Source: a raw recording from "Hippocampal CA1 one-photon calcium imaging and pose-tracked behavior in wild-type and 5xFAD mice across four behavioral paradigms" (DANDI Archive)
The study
An archive of one-photon miniscope recordings from dorsal hippocampal CA1 of wild-type and 5xFAD (Alzheimer's model) mice given saline or the NMDA-receptor blocker MK-801, in open fields and a contextual fear task. It was collected to ask how CA1 cells represent place, movement, objects and context.

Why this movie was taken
One of 201 sessions, not chosen for its content. A freely moving wild-type male, 12 months old, explores a round 98 cm arena on day 2 of 3. The clip starts 261 s into the session, about 6 min after MK-801 (0.3 mg/kg i.p.). GCaMP6s brightens as calcium rises in active neurons. Left: fluorescence through a GRIN lens. Right: local dF/F above each pixel's 30th percentile, diffuse background removed, black 0 to white +13.8%; field-wide changes show only on the left. The 178 frames cover 59.43 s, each averaging 10 camera frames (about 0.34 s); pixels 2.53 µm. Authors' motion-corrected video; lossy compression leaves blocky texture. Behaviour is not shown, but was scored: by the wall throughout; about 1 cm/s until 24 s, then variable, up to 12 cm/s; rearing 46.2-46.7 s.

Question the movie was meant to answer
Which parts of the CA1 field change in fluorescence, when, and is there any relation to the mouse's movement?

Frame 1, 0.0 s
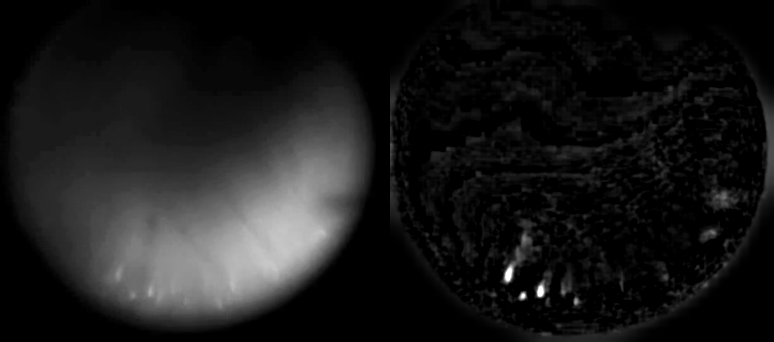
The tissue is dorsal CA1, whose pyramidal neurons pack their cell bodies into a thin layer and send apical dendrites into stratum radiatum. In other work, many of these neurons fire as place cells, driven by CA3 and entorhinal input, under inhibition from local interneurons. Each burst of spikes admits calcium through voltage-gated channels; GCaMP6s binds it and brightens within a fraction of a second, then fades over a second or more, so it reports recent bursts rather than single spikes. MK-801 blocks open NMDA-receptor channels on both pyramidal cells and interneurons, so it can weaken synaptic drive or release cells from inhibition. Imaging of CA1 in other mice found dimmer cells and more correlated pairs after 0.2 mg/kg (PMC11592077). Six minutes after injection, its effect is probably still building, and without a saline comparison this clip cannot isolate it.

At the start, with the mouse by the wall and nearly still, activity is sparse: about three compact, soma-sized sources are strongly elevated along one edge of the bright tissue, with weaker neighbours and a faint hazy source farther along the same arc. A second faint patch beyond it lies over a dark shadow, perhaps a vessel, where the background estimate is unreliable, so it need not be cells. Dim tails run from several sources toward the field's interior. They are probably apical dendrites seen side-on, since another recording from this mouse shows thin processes running inward from the same arc, although lens aberration could also stretch cells. The dark interior shows no clear cellular signals, perhaps because expression or focus is poor there.

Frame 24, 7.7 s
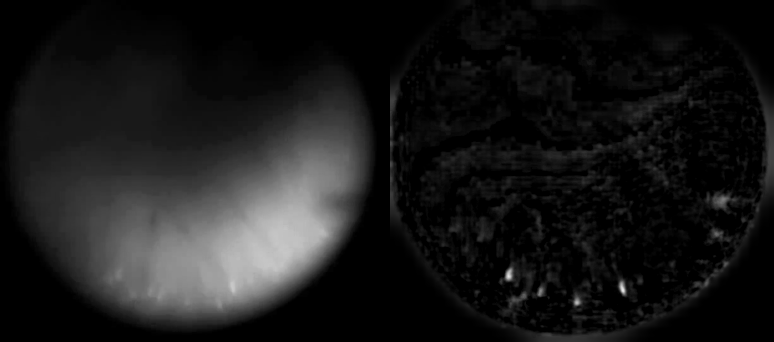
Activity passes from one small set of CA1 cells to another while the mouse barely moves (about 1 cm/s). Of the three cells active at the start, two fade gradually over about 6 s. The third dims by 2.7 s, brightens again by 4.0 s and is weaker by 7.7 s. GCaMP6s rarely stays up this long after one brief burst, so these cells, and the rebounding one most clearly, probably fired repeatedly.

Other cells along the arc switch on at different times: one toward its far end by 2.0 s, two between it and the first group at 3.4-4.0 s, a mid-arc cell at 6.4 s and another at 7.1 s. The first four each lose half their signal within about 2-3 s, as expected when calcium is cleared after a short burst, whereas the last is still strong at 7.7 s. The staggered onsets argue against one shared population burst, and the raw background stays within a few percent. Turnover at near-constant place and speed is hard to assign to locomotion; internally driven firing, small head movements or MK-801 could contribute. The diffuse patch at the far end holds steady, but it lies over a dark shadow and is probably left over from background subtraction rather than activity.

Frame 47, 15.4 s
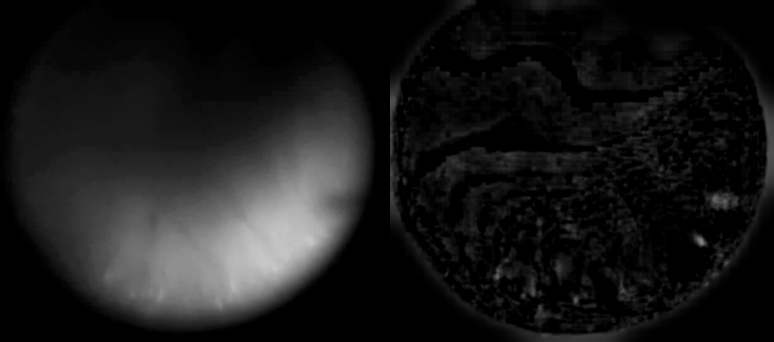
Activity thins out along the CA1 arc as the cells active at 7.7 s wind down, while one neuron near the far end takes over as the strongest source. That neuron appears by 11.4 s and is still elevated at 15.4 s. Its signal peaks near 13.1 s, dips around 15 s and partly recovers, which is hard to explain by a single brief burst, so it probably kept firing.

The others decay at different rates. The rebounding cell of the first group is largely faded by 11.4 s and keeps sinking, while a separate source about 30 µm beyond it, silent until then, appears at 13.4 s, peaks at 14.1 s and is at half strength by 15.4 s. One of the first three cells flares again at 8.4 s, and a small cluster beside it stays lit until about 10 s. A mid-arc cell gains an inward tail from 8.7 s, then brightens as a compact spot at 11.1 s. The tail's transient rise fits calcium entering an apical dendrite, though an overlapping neighbour is possible.

The mouse still moves at about 1 cm/s and the raw background is nearly level, so mean speed does not explain which cells fire. Recurrence in the same cells suggests renewed drive to particular neurons, perhaps tied to place or head direction.

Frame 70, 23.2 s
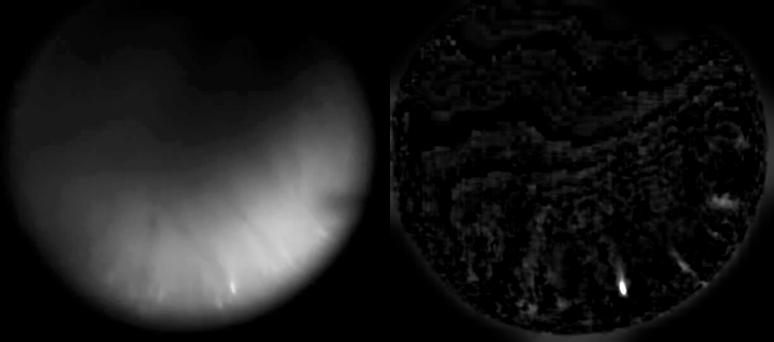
A brief lull divides two bouts of CA1 firing. The far-end neuron that dominated at 15.4 s fades by 16.8 s, as two other cells brighten along the arc: a compact one and an elongated one beside it. The compact cell declines over the next 3 s, which a single burst followed by calcium clearance could explain. By 20.5 s few compact sources remain.

By 21.8 s one neuron shows the strongest signal of this interval, visible even in raw fluorescence, and it stays high at 23.2 s. It lies at the site of the cell that fired at 7.1 s and at or beside the elongated source seen at 16.8 s, so the same cell has probably been driven again, though an overlapping neighbour is possible. Its inward tail peaks at 22.2 s and is down by half by 23.2 s while the soma stays bright; thin dendrites probably clear calcium faster. Two weaker signals join it: a source at the outer rim of the arc from about 21.2 s, and a thin inward process nearer the far end around 22-23 s.

With the mouse still near 1 cm/s and the raw background nearly level, mean speed does not explain the lull or the new burst.

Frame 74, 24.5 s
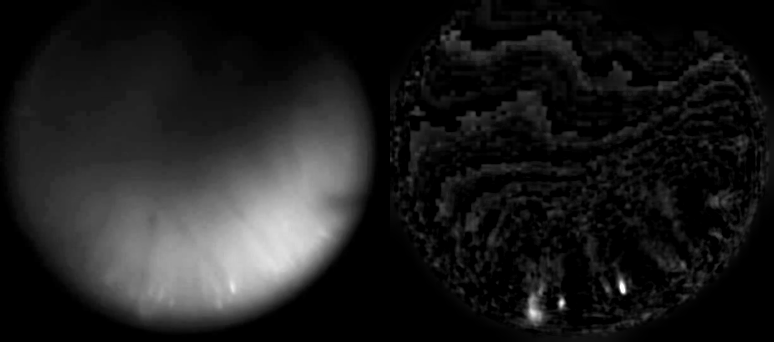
CA1 recruits a compact neuron and re-excites its neighbour just as the mouse's slow phase ends near 24 s. The compact neuron switches on by 23.5 s, within one frame, as expected for a burst that opens voltage-gated calcium channels. Beside it, a broader source at the outer rim, weakly lit since about 21 s, strengthens abruptly at 23.8-24.2 s and gains a hazy inward plume; this could be a soma with its apical dendrites, or several overlapping cells at different depths. The neuron strong since 21.8 s is still elevated but weaker, so its calcium is probably clearing after its last spikes.

The raw fluorescence now rises across the field, by about 8% in the bright tissue between 23.5 and 24.5 s, the first field-wide change so far. The mouse is speeding up from about 1 to 4 cm/s. The rise may reflect summed calcium in dendrites, axons and out-of-focus cells as arousal or movement increases, but blood-volume or focus shifts could contribute. The compact cell fired before this rise was clear, so the coincidence does not show that movement drove it. The far-end patch fades as the field brightens, as a subtraction residue would.

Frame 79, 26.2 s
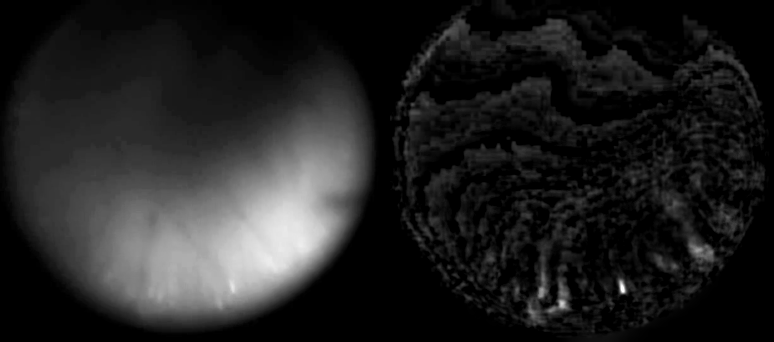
CA1 activity spreads along the arc as the field-wide rise begun near 24 s continues with the mouse's acceleration from about 4 toward 7 cm/s. By 26.2 s raw fluorescence is about 15% above its earlier level in the bright tissue and proportionally more in the dim interior, so the rise is not confined to the layer where cells are seen. It may be diffuse calcium signal from dendrites, axons and cells out of focus; blood volume or depth of focus could add to it. The source of the rise cannot be separated here.

A hazy source between the neuron strong since 21.8 s and the far end peaks around 24.8-25.2 s, then fades. A neighbour closer to the far end appears by about 25.5 s and grows, with a long inward streak. The blurred outlines suggest out-of-focus cells or bundled dendrites, and some of this signal may be uneven background that subtraction missed.

The compact cell that fired at 23.5 s gains an inward tail by 25.5 s while its soma remains lit. Renewed spikes invading the apical dendrite and opening voltage-gated calcium channels could explain this delay, as could an overlapping cell. A second tailed source appears beside it by 26.2 s, as the broad source fades. The strong neuron fades slowly, so it may have kept firing. Recruitment accompanies the start of running, but its staggered timing argues against a single movement-locked burst.

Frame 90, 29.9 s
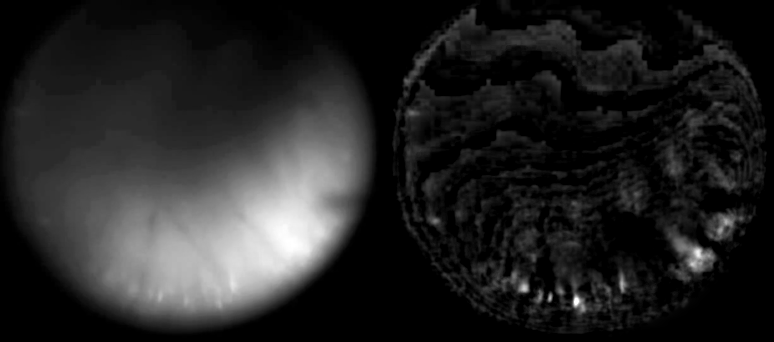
CA1 firing shifts between neighbouring neurons while background fluorescence stays high. By 26.9 s two adjacent cells, one at the site of an already tailed source, light up strongly enough to show in raw fluorescence. They then fade over 2-3 s, consistent with bursts followed by calcium clearance. The tailed source beside them has a long inward plume at 27.5 s, and its soma peaks around 28.2-28.5 s, after the plume has begun to shrink. Early dendritic calcium entry could explain that order, but the plume may include the neighbours' dendrites. As this trio weakens, another compact cell appears by 29.2 s.

At the neuron strong since 21.8 s, calcium stops falling around 28 s and the process next to its soma brightens at 28.2-28.5 s, so it probably fired again. Toward the far end, a source compact at 26.9 s broadens into a hazy patch by 29.2-29.9 s and brightens the raw tissue there; several out-of-focus cells and dendrites probably contribute.

The mouse is now running at about 7-10 cm/s, and the raw field holds roughly 20% above its level before the run. In head-fixed mice, CA1 calcium events rose from about 1.7 to 2.8 per minute with running (PMC10641898), so more recruitment is plausible. These staggered onsets still cannot be matched to individual movements.

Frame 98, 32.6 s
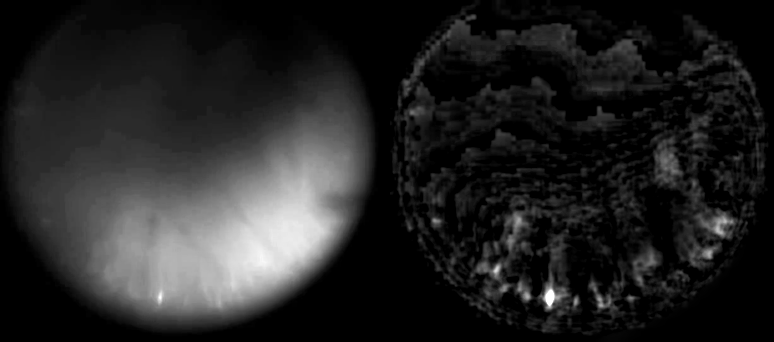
Two nearby CA1 neurons begin strong bursts between 30.2 and 30.9 s but then follow different courses. One, at the site of a source still weakly lit at 29.9 s, becomes the strongest cell and stands out in raw fluorescence, where it is still near its peak at 32.6 s, so it probably fired repeatedly. Its inward plume is clearest at 31.2-31.6 s, then fades while the soma stays bright; faster calcium clearance in thin apical dendrites, or spikes that no longer invade them well, could explain this. The other cell dims within about 1.5 s, as expected after a shorter burst. The compact cell between them, recruited by 29.2 s, is also fading.

The hazy source toward the far end shrinks, and the raw fluorescence there falls, so the out-of-focus activity is probably subsiding locally. A diffuse patch grows between it and the bursting pair by 32.2 s, and weaker sources appear on the pair's other side by 32.6 s. Activity thus continues to redistribute among cells while the mouse runs fastest, about 12 cm/s. The field-wide signal is then at its highest so far, about 22% up, so it follows the run's overall speed better than any single cell does.

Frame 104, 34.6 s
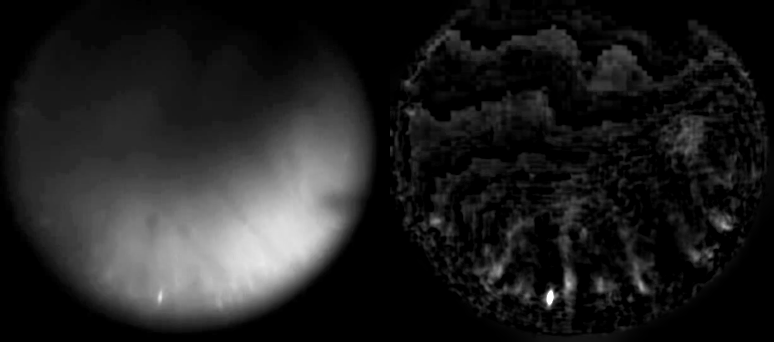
CA1 now lights up a long radial process beside the neuron that has dominated since 30.9 s. The streak, faint at 33.9 s, is elevated along 200 µm or more by 34.2 s, its whole length within one frame. At 34.6 s its inner stretch has dimmed slightly while the end near the cell-body arc brightens. That length suits apical dendrites crossing stratum radiatum. Spikes invading the tree could light it almost at once, with the thicker proximal dendrite and soma still accumulating calcium, though a bundle of overlapping dendrites could look the same. Farther along the arc, a hazy source sharpens into a second tailed source by 34.6 s.

The dominant neuron has lost only about a tenth of its peak signal, so it probably kept firing. Toward the far end, one of two neighbouring sources peaks near 33.2 s and both then weaken. Raw fluorescence across the field falls by about 5% between 34.2 and 34.6 s, as the mouse slows from about 9 to 3 cm/s, even while individual cells are recruited. The field-wide signal thus goes down with slowing as it went up with acceleration, whereas local recruitment does not. The two signals therefore need not share a driver.

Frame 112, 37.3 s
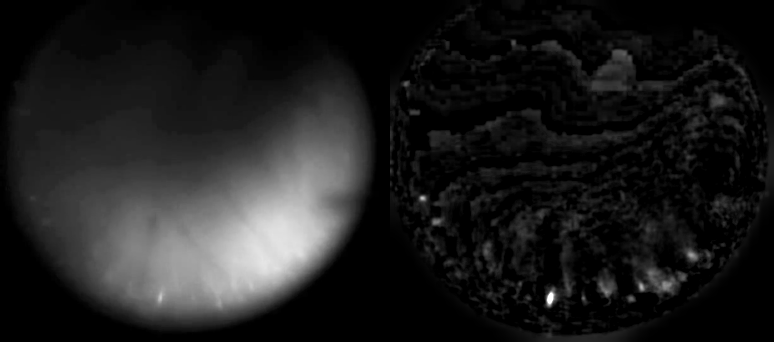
CA1 activity now concentrates in a cluster toward the far end as the dendritic signal beside the dominant neuron dies away. The radial process keeps only its end near the cell-body arc bright at 34.9 s and is faint by 35.6 s. Most of its length loses half its signal within about 1-1.5 s, so the inner part may drop out of sight first mainly because it was dimmer; faster clearance in thin apical dendrites is not needed here.

The second tailed source is clearer: its tail weakens while its soma stays bright to about 35.9 s, then fades. Beside it, a hazy patch appears by 35.6 s, spreads by 36.3 s and persists, probably several out-of-focus cells joining at slightly different times. A source between it and the radial process strengthens by 36.3-36.9 s, and the tailed cell's compact soma re-brightens at 37.3 s, suggesting renewed firing.

The dominant neuron remains lit after more than 6 s but has lost about a third of its peak signal, so its firing is probably tapering. Raw fluorescence stays well below its level during the run, dipping at 35.3 s, partly recovering at 36.3 s and dipping again at 37.3 s while the mouse moves at about 3 cm/s. These swings and the local turnover do not share their timing.

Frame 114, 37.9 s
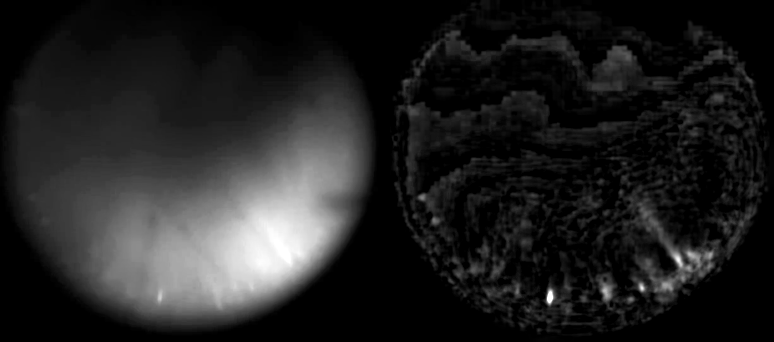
CA1 activates a second long radial process, this time within the cluster toward the far end, right beside the compact cell that re-brightened at 37.3 s. The process appears by 37.6 s as a streak about 200 µm long, with a broad, hazy inner end. By 37.9 s the haze has thinned while the end at the cell-body arc has become the brightest part, and the streak stands out in raw fluorescence.

This resembles the process seen at 34.2-34.6 s. Spikes invading apical dendrites and opening voltage-gated calcium channels could produce it, with calcium building further near the soma. Distal synaptic input leading the soma is also possible, and 0.34 s frames cannot show which way the spikes travelled.

Several small neighbours light up beside it, suggesting a few cells recruited nearly together. At the same time raw fluorescence rises across the whole bright tissue, by about 7% in the single frame to 37.6 s and 9% by 37.9 s, so the event is not purely local: a broad network or arousal signal may have risen with it, although blood volume or focus cannot be excluded. Mean speed is still low, about 3 cm/s. The dominant neuron joins neither change and keeps fading.

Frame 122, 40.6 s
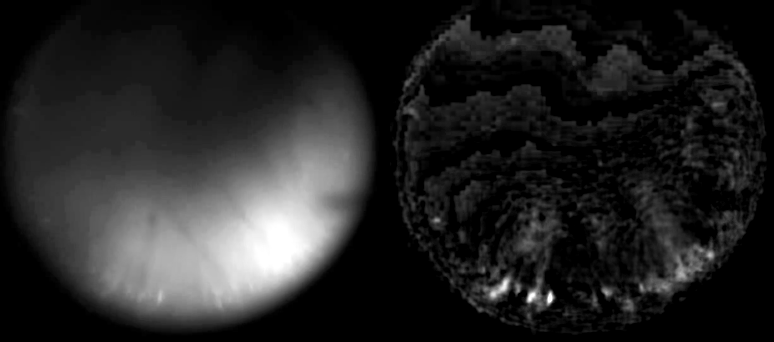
CA1 firing shifts from the far-end cluster to neurons on the opposite side of the dominant cell. The second radial process fades from its inner end: there calcium halves in under 1 s, against more than 2 s at the arc side, which fits faster clearance in thin apical dendrites. Between it and the dominant cell, a hazy source peaks near 38.3 s and a compact neighbour around 38.9-39.3 s; both then weaken.

On the other side, a diffuse plume strengthens by 38.9-39.3 s and partly subsides. An elongated source farther along climbs from 38.9 s, and between 39.6 and 40.3 s a compact soma beside the dominant neuron switches on; both show in raw fluorescence. A thin inward process appears with them, probably an apical dendrite invaded by spikes. The earlier plume could reflect dendritic input or out-of-focus neighbours, so it need not belong to these cells.

The dominant neuron is still visible after nearly 10 s but is down to less than half its peak, so slow clearance, tapering firing or both could explain it. Meanwhile raw fluorescence climbs field-wide to about 25% above its level before the first run, peaking at 40.6 s as the mouse speeds up from about 4 to 8 cm/s. This is a second rise of the field with running.

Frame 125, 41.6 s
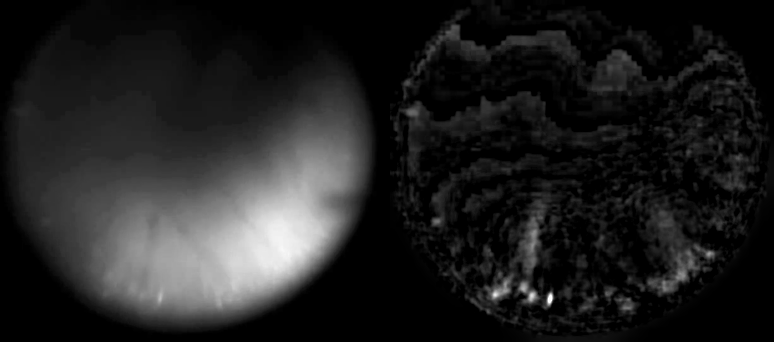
CA1 activates a third long radial process, on the side of the dominant neuron where the two cells had just lit up, but this time without a strong soma burst. Broad inward haze at 40.6 s gives way by 41.0 s to a bright streak, which lengthens toward the cell-body arc by 41.3 s and is dimming by 41.6 s. A small source rises near its arc-side end, while the compact soma and elongated source beside it fade.

The two earlier processes ended with their arc-side ends brightest; this one stays strongest along its shaft. Calcium may have entered mainly through voltage-gated channels in apical dendrites, with weak spiking at the soma, or the parent soma may lie out of focus.

The dominant neuron, now below half its peak, stops declining for about a second, which hints at renewed firing. Raw fluorescence falls across the bright tissue, from about 25% to 15% above its level before the first run, while the dendritic signal persists. The two therefore again appear separable, and a blood-volume or focus contribution to the decline remains possible.

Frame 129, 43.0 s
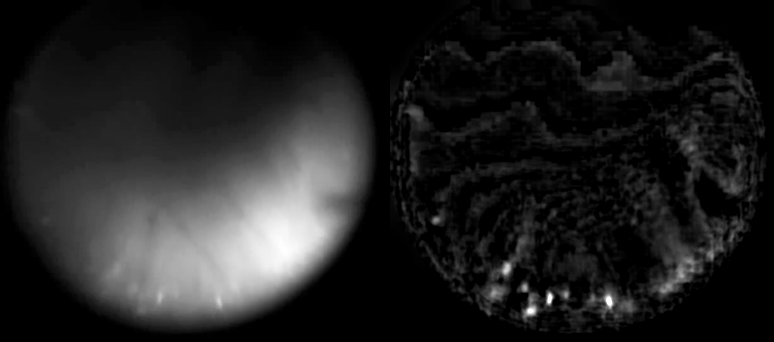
CA1's third radial process shuts down as cell bodies nearby take over. The process broadens at 42.0 s, then its inner stretch fades first, leaving a short remnant near the cell-body arc by 42.6 s. A compact soma beside that end lights up by 42.3 s and is still elevated at 43.0 s. It may be the parent cell, so the earlier reading of a dendritic signal without a strong soma burst is less certain; the soma may simply have lagged. Dendritic input leading to somatic firing would fit, but an adjacent cell recruited separately would look the same.

Two other neurons switch on at 42.6 s and strengthen by 43.0 s, one on each side of the dominant cell. The one toward the far end becomes as bright as the dominant neuron and stands out in raw fluorescence, without a long dendritic streak first. That match partly reflects the dominant neuron's own decline, to about a third of its peak after 12 s.

Raw fluorescence first sinks to its lowest point since 37.3 s, as the mouse slows to about 3 cm/s, then steps up by about 7% across the field at 43.0 s, one frame after the two cells switch on. The near-joint onset hints at shared drive or arousal, but no particular movement is scored at that moment.

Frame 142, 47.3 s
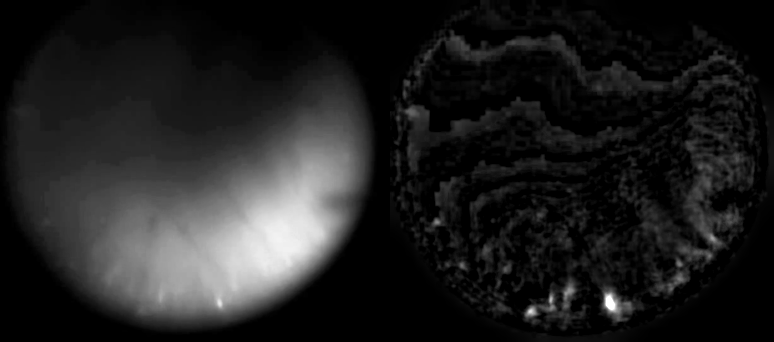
The CA1 neuron that had led since about 30.9 s completes a decline under way since about 34 s, and its neighbour toward the far end takes over. The old cell is near its resting level by 47.3 s. Its long fade fits tapering firing, slow calcium clearance, or both. The neighbour gains an inward tail at 43.6-44.3 s, shrinks by 45.0 s, then rises again from 45.7 s and nearly doubles between 46.7 and 47.3 s to become the strongest source, so it probably fired at least two bursts. Its first tail follows the soma, which fits spikes invading the apical dendrite.

Two longer radial processes also light up. One, near the site of the third process, appears by 45.0 s and is mostly gone by 46.0 s. Another, between the old and new dominant cells, appears at 46.3 s, spans about 200 µm at 46.7 s and is a short remnant by 47.3 s. A source at its base was already lit at 46.0 s, before the rearing at 46.2-46.7 s. The process overlaps rearing and the neighbour's steepest rise comes just as rearing ends, but one coincidence shows no link.

Raw fluorescence drifts down modestly, with no field-wide surge during rearing. It also fails to rise during the mouse's 11 cm/s run at 44-46 s, so it does not track speed at every moment.

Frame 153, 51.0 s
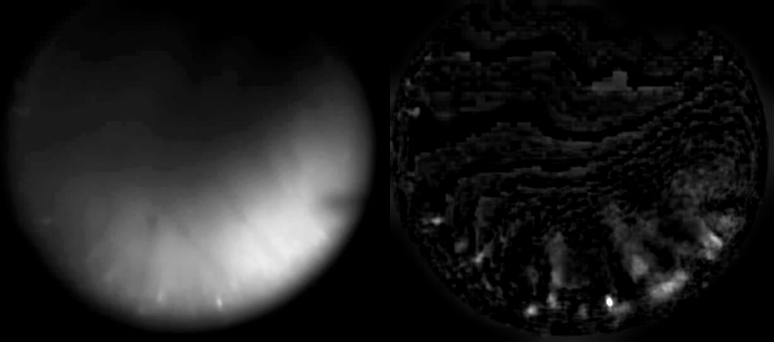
CA1 activity shifts from a few strong cell bodies toward diffuse, dendrite-rich signals. The neuron that took over by 47.3 s fades gradually but remains lit; that slow decline fits tapering firing with calcium clearance, and a small neighbour beside the old dominant cell flares around 48.3-48.7 s, then weakens.

At the far end, a long inward plume is bright at 47.7-48.0 s and largely fades by 48.7 s, while its arc-side end persists to 51.0 s. This repeats the inner-first loss seen in some earlier processes, consistent with fast clearance in thin apical dendrites. Between it and the dominant neuron, a broad band along the arc strengthens slowly, probably several out-of-focus cells rather than one burst.

By 51.0 s two hazy inward plumes appear on either side of the dominant neuron, without equally strong new somata. They could be dendritic calcium or deeper cells. Raw fluorescence falls from about 21% to 14% above its level before the first run between 48.7 and 51.0 s, with the mouse at about 2-3 cm/s, so the plumes are not a field-wide rise. The field signal again declines during slow movement, while nothing ties the local events to a particular act.

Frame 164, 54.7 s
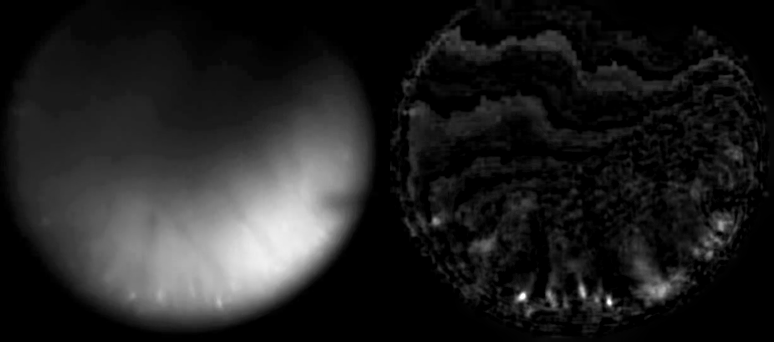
CA1 moves from a quiet, mostly dendritic phase into renewed firing of several neighbouring neurons. The hazy plume on the dominant neuron's side away from the far end fades by 52.4 s, partly returns by 53.4 s and brightens strongly at 54.1 s. By 54.7 s most of its length has dimmed, while the weak source at its arc-side end remains lit. That loss suggests brief calcium entry into apical dendrites, perhaps driven by CA3 input, though overlapping deeper cells remain possible.

Somata follow on either side of it: a compact neuron, weak at 54.1 s, becomes the strongest source by 54.7 s and shows in raw fluorescence, while a tailed cell between the plume and the dominant neuron is clear by 54.7 s. These clustered onsets hint at shared drive or reduced inhibition. The dominant neuron dims slowly, by tapering firing, slow clearance or both.

The broad band and plume toward the far end persist, consistent with out-of-focus activity. Raw fluorescence reaches its lowest level since running began, at 52.0-52.4 s, with the mouse at about 2 cm/s, then climbs by about 8% by 54.7 s as the mouse speeds up to about 7 cm/s. The field-wide signal thus rises with running once more, and this time several cells are recruited as it does.

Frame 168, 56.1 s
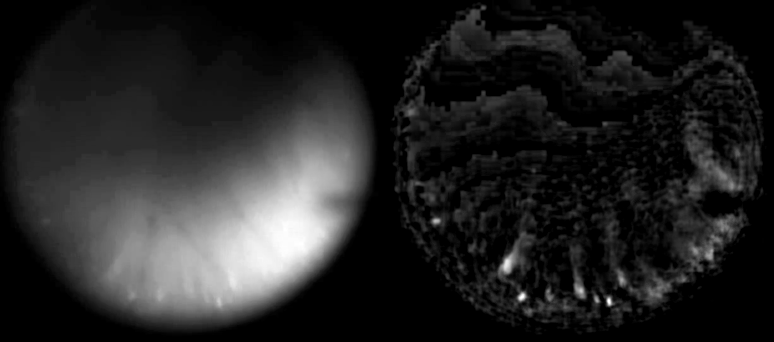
CA1 recruits several radial processes in quick succession, so dendritic calcium signals now join the firing that resumed near 54 s. A streak about 150-200 µm long lights up by 55.1 s beyond the compact neuron. Its arc-side end brightens further by 55.4 s and stays strong at 56.1 s as the inner part fades, again consistent with faster clearance in thin apical dendrites. By 55.7 s the tailed cell beside the dominant neuron gains a broad inward streak, and another source appears on the dominant cell's far-end side, with its own faint streak by 56.1 s. In the tailed cell the soma was lit first, which fits spikes later invading its dendrite, though an overlapping neighbour is possible.

The compact and dominant neurons remain lit, through repeated firing or slow clearance. Raw fluorescence rises further, to about 25% above its level before the first run, and haze spreads at the far end as the earlier plume there fades. The mouse is moving at about 6-7 cm/s, so this is another field-wide rise with running. Shared excitatory drive or reduced inhibition could explain the clustering, but a blood-volume or focus change may add to the rise, and no single cell can be matched to a particular movement.

